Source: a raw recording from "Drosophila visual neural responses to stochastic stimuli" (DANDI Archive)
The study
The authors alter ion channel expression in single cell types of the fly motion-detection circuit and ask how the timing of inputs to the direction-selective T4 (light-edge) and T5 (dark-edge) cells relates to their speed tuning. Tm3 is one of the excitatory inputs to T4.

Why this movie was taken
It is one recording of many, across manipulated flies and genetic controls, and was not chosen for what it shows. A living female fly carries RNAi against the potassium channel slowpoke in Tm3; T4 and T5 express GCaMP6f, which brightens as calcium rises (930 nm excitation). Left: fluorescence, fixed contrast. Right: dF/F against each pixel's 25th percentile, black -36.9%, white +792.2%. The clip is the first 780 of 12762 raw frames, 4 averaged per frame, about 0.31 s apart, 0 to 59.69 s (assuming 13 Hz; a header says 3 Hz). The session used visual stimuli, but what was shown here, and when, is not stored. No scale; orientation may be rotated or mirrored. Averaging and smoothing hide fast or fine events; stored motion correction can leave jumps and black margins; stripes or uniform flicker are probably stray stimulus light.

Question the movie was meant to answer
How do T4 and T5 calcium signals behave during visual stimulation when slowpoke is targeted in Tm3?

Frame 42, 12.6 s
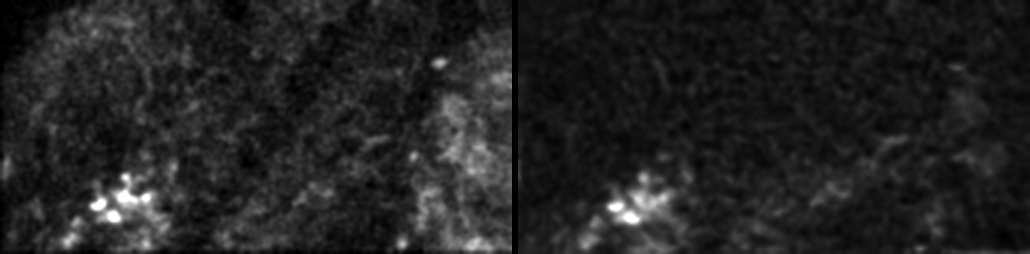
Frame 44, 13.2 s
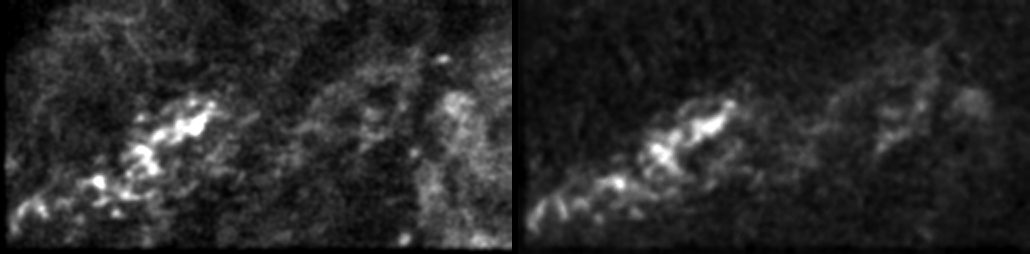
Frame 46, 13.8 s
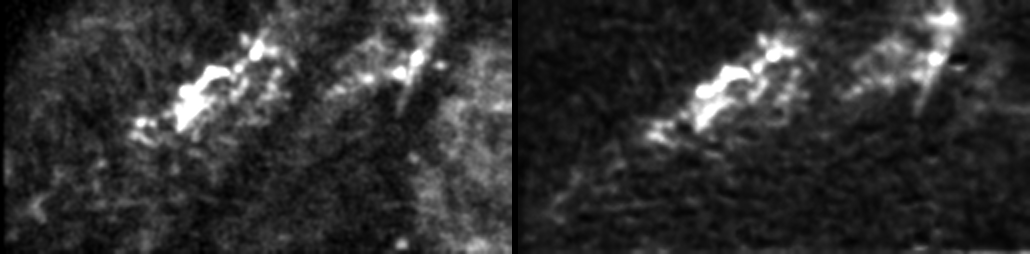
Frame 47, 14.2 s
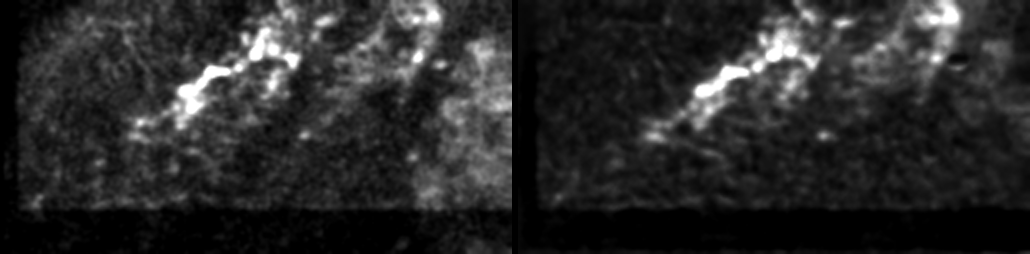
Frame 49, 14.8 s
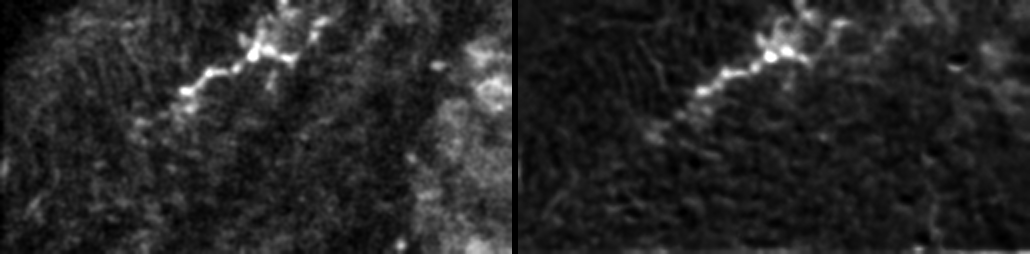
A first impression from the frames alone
Two neurite bands carry the same front in parallel, in opposite directions on two occasions, along partly separate strips. Frames 44-47 show activity climbing two bands together. Frames 105-113 show it descending two bands together, and the second pair lies mostly beside the first. Both episodes occur while stray light rises (from the notes). T4 axons are known to sort by preferred direction into lobula plate layers, and retinotopy would turn a moving edge into a travelling front. Inference: opposite light edges recruit different direction-tuned T4 subtypes, and each subtype is seen in two compartments. What the two compartments are remains unexplained. A slow depth change between the episodes could contribute to the offset.

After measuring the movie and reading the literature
Opposite moving edges light neighbouring motion-cell layers
In a fly's motion-detecting tissue, one bright edge sends a wave of activity up two bands and a later one sends a wave down two mostly neighbouring strips, as expected if edges moving in opposite directions drive differently tuned cells that share one map of visual space.

T4 cells respond to moving light edges and T5 cells to moving dark edges. Four subtypes of each prefer four directions and end in four layers of the lobula plate, a map of visual space. Are the two sweeps here more than that?

The sweeps are real. In the first, activity climbs two bands together; about 20 s later it descends two bands together. Onset follows position with correlations of 0.95 and 0.71, then -0.94 and -0.96, and the bands keep within about one to two frames of each other at matched rows. The second pair lies mostly beside the first, but a quarter of strongly active pixels are shared and the outer strips merge near the top.

The stimulus log is missing, but stray light rises, falls, rises and falls, with neural events at each change. The dark events give an independent test, having played no part in defining the strips. Their direction map matches the light one in 6 of 6 movies, three of them genetic controls. Along one axis per movie, the front reverses between the two light sweeps in 5 of 6 and between the two dark sweeps in 6 of 6. The knockdown is therefore not needed.

Several results go the other way. The inner band alone does not clear its null (6% of shifted maps match as well). One control shows no light reversal. At the third light rise the first strip is preferred in 3 of 5 movies, with one equal and one opposite. A test against drift holds in 5 of 6.

Could processing produce it? Averaging four frames and smoothing blur lag and strip edges, but would not reverse a front or match dark to light maps. Repositioned frames are few. One imaging plane hides overlap in depth, and the 60 s excerpt gives one sweep per direction, so repeatability in this fly is untested.

The outer pair is best read as ordinary: oppositely tuned subtypes in adjacent layers, swept by a retinotopic front. The nearest paper opened maps such layers with light and dark edges. Edge directions and layer identity remain inferred.

The claim that T4 appears in two compartments is only partly supported. Some inner pixels respond strongly to a dark edge, suggesting T5 too. A mirror-ordered pattern across the gap could mean four layers driven in pairs by an oblique edge, but that is seen in this movie alone. The source paper could not be opened. Registration, the stimulus log and the remaining frames would settle the inner band.

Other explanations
(a) Slow depth or lateral drift makes the strips differ (about 5% for the outer pair). Against: the drift test in 5 of 6 movies, stable structure. For: rec_15982384 fails that test; drift could still add to the inner offset, which is not independently confirmed.
(b) Stimulus light or motion-correction jumps (about 1%). Against: signal sits on beaded neurites, rises several-fold after background subtraction, and jumps affect few frames.
(c) Untuned tissue swept twice with random recruitment (about 6%). Against: light-dark matching 6 of 6. For: 25% shared pixels, and third-rise preference in only 3 of 5.
(d) Inner band is medulla T4 dendrites (about 35% for that band). For: borders cell bodies across a dark gap; little dark response in its L1 strip. Against: strong D2 pixels, since T5 has no medulla arbour (established knowledge).
(e) Inner band is layers 3/4 driven by an oblique component. For: mirror order L1-L2-gap-L2-L1. Against: 0 of 3 second compartments tested show a supported split, and the inner matching is not significant.
(f) Effect of slowpoke RNAi in Tm3: not needed, since the three controls show the strips.

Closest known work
Nearest: PMC8769539 (passages opened). GCaMP6f in T4/T5 lobula plate terminals with ON and OFF edges in eight directions; layers A and B prefer opposite directions, terminals are retinotopic, and local recordings often show four or two subtypes. Same: opposite-direction layers for both polarities. Differs: tuning maps rather than travelling fronts; no second compartment in the passages read. Left as new: only the inner band's parallel front, of unsettled identity.
PMC5582866 (passages opened): T4 (ON) and T5 (OFF) subtypes project to four layers, direction selectivity about 0.8. Differs: no paired bands in the passages read.
PMC5047565 (passages opened): T4/T5 terminals, cardinal and diagonal gratings activate specific sublayers. Differs: gratings, no fronts.
PMC6797552 (abstract only): second optic chiasm, axis inversion between medulla and lobula; not opened further.

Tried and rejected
Plain L1-L2 correlation is positive at zero shift (0.31; outer 0.40 and inner 0.31 above their nulls), so strips are not exclusive. Within this movie's outer band plain L1-D1 (0.15) and L2-D2 (0.36) did not beat their nulls (18% and 9%), and inner D1-L2 (0.23) did beat its null (2.6%), against my reading. Inner light-dark matching is not significant (6%). Strip traces defined by L1/L2 are circular for light and were used only for dark events. An oblique axis hid the inner L1 front (rho 0.21); image rows give 0.71. Separate x and y correlations in other movies did not always reverse (rec_15982509 and rec_15983250 in part), so a single fitted axis was used; its L1 value is fitted, the other three are not. The cell-body front (+0.67, -0.5) rests on a low threshold and is not relied on.

